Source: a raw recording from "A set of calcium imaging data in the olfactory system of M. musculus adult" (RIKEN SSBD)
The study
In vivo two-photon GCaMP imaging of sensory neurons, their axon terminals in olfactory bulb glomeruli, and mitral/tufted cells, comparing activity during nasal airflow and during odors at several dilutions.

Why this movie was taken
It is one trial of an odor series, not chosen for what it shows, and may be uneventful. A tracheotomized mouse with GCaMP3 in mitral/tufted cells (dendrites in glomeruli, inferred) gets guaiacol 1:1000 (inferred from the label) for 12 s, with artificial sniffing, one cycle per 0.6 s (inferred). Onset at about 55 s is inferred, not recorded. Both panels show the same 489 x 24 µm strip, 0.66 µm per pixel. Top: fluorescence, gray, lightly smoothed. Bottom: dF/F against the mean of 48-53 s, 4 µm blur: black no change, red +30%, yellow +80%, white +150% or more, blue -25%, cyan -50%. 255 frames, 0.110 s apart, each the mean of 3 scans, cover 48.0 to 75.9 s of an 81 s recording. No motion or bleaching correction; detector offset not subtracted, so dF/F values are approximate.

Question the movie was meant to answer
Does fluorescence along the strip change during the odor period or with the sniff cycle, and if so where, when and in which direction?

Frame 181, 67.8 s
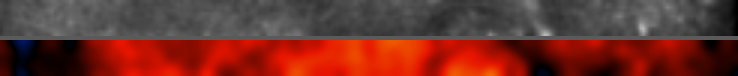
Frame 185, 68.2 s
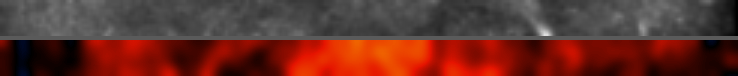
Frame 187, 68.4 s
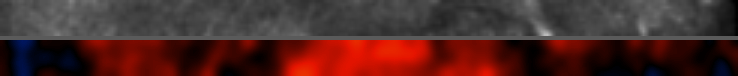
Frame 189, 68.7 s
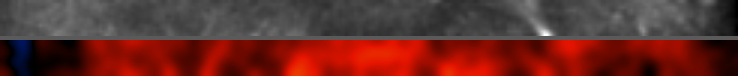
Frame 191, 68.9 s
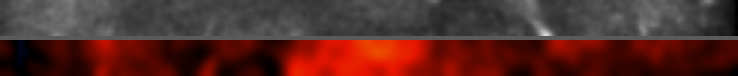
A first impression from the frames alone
One glomerulus-like zone stays active more than 8 s after odor end and carries almost no sniff rhythm. The frames show the dim zone still about 20-48% above baseline from the collapse of its stronger neighbours (about 67.4-67.9 s) to the last frame, in slow irregular swings. The neighbours clear within about half a second, so GCaMP3 decay alone cannot explain it. During the odor the zone was also tonic (35-55%) and built up slowly over the first sniffs. My notes record persistence in three repeats, weaker in one. Inference: the zone may receive tonic or prolonged transmitter release, retain odorant at slowly deactivating receptors, or hold a network plateau among mitral and external tufted dendrites. Other work reports glomeruli with unpatterned tonic input or activity lasting seconds after odor, so the class is known; its coexistence with strictly sniff-locked neighbours within about 100 µm deserves attention.

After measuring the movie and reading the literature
One smell zone stays active after odor ends
In four of four repeats in one field of a mouse's smell center, one patch of nerve-cell branches stayed bright for at least eight seconds after an odor, with no detectable sniff rhythm, while the sniff-following patches beside it dimmed quickly.

What could not be tested comes first. All four trials are one odor at one strength in one field, so this is one zone. There was no blank, second odor, dilution, input signal or second animal, and the likely source paper could not be read.

The strip seems to cross several glomeruli, the balls of fibers where receptor axons meet mitral and tufted dendrites. During guaiacol most brighten and pulse with each sniff. A dim zone in the middle also brightens, and in four of four trials it stays bright after the odor. In the last three seconds it keeps 37-74% of its odor level; the wide, dome and right zones keep at most 13%. Every post-odor frame exceeds the zone's pre-odor maximum in three trials, and 65 of 71 frames do in the fourth, which declines. A second trial also declines.

Slow indicator decay fails, because larger neighboring signals halve quickly. Motion is small. The baseline choice, averaging and excerpt cannot create such a zone, though the display inflates dF/F and the excerpt hides the ending. The zone's slow swings grow after odor in four of four trials and are mostly absent from neighbors. Weaker residues elsewhere mean that it is the strongest persistent place, not the only one.

After odor no sniff ripple is detected in four of four trials, while neighbors still ripple. Artificial ripple of the dome's relative size would have been caught in three trials, and mostly in the fourth; a weak one would be missed. During odor the zone does ripple. This is likely borrowed light, since it is least in the zone and grows toward bright neighbors, but its phase lags more than the dome's in three of four trials, so part may be its own.

Uncorrected, the zone drops at odor end in four of four trials. After removing light sized by the ripple the drop disappears within error in three, and the main trial rises slightly. With a larger correction it becomes a rebound. Persistence is therefore shown; indifference to odor end is inferred.

The mechanism is open: lasting receptor input and a self-sustaining network state are about equally likely.

The class is known. Tonic, breathing-independent and slowly ending glutamate signals exist beside rhythmic ones, odors can trigger long mitral bursts in rats, and mitral calcium can outlast its input. What remains is one repeatable case: a zone active for at least eight seconds after odor, swinging slowly, directly beside sniff-locked zones.

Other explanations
1. Neighbor light causes the post-odor signal: about 2%. Neighbors are near baseline and the zone is the largest post-odor change in the averaged profile in 3 of 4 trials; in trial 11 it is about equal to the one near column 100. The rival does explain much of the raw odor-period rise (0.040 of 0.097 in the main trial, about 35-55% over trials).
2. GCaMP3 decay: below 1%. Larger neighbor signals reach half by 67.6-67.9 s in 4 of 4 trials; the zone does so at 70.7-71.7 s or never.
3. Drift, focus or brain motion: about 4%. Shifts are small and the borders repeat. Against me: other places keep 0.11-0.22, so a small general offset is possible.
4. Spontaneous state unrelated to odor: about 6%. Against me: the zone has a short pre-odor swing in trial 13 and ramps before odor in trial 14 (to 0.18). All four step up at onset.
5. Rebound after odor: about 12%. At bleed 0.30 the zone would rise at odor end by 0.31, 0.17, 0.14, 0.18 and at 0.40 by 0.32-0.47. Sniff and offset calibrations give 0.05-0.20, but the onset step, if wholly bleed, gives 0.24-0.40.
6. Display, averaging or excerpting: below 2%. dF/F against 48-53 s cannot create a late rise confined to one zone, and the gray panel shows it without that division. Averaging three scans (0.110 s) dampens the 0.6 s sniff equally in all zones. Black level inflates dF/F size in dim zones, but not the time course. The excerpt hides the ending.

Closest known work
Nearest opened: PMC8059884, glutamate imaging on mouse mitral/tufted dendrites. Same: for one odor, some glomeruli follow breathing and others do not; tonic rises and prolonged rises returning slowly after odor. Left as new: a calcium signal lasting at least 8 s after a 12 s odor with its own swings beside sniff-locked zones, in one field.
PMC4254087 (opened): rat mitral cells; odors in silent periods trigger prolonged bursts. Differs: single cells, asynchronous between neighbors, mostly respiration-entrained.
PMC6597857 (opened): mitral responses outlast sensory input, often beyond 4 s. Differs: single inhalations.
PMC8578712 (opened): tonic versus inhalation-linked signals; no long post-odor state in the passages read.
PMC3578271 (opened): juxtaglomerular off-cells; different cells, 2 s pulses.
PMC8127944 (opened): analysis leaves out offset.
PMC3761593 (Patterson 2013, odor afterimage): not in the open collection. Matsumoto 2009, odor-induced persistent mitral discharge: title only, in a reference list.

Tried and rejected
Tested and rejected as causes of the post-odor signal: motion and focus, indicator decay, bleed-through. Sniff detection was checked on neighbors and by adding artificial ripple: it works at the dome's ratio in three trials, is incomplete in trial 11, and misses weak ripple. Unlisted trials were refused. Not upheld: a slow build-up as a clear property of the zone, and exclusive persistence (weaker residues exist elsewhere). Weakened: indifference to odor end, which depends on the bleed correction.

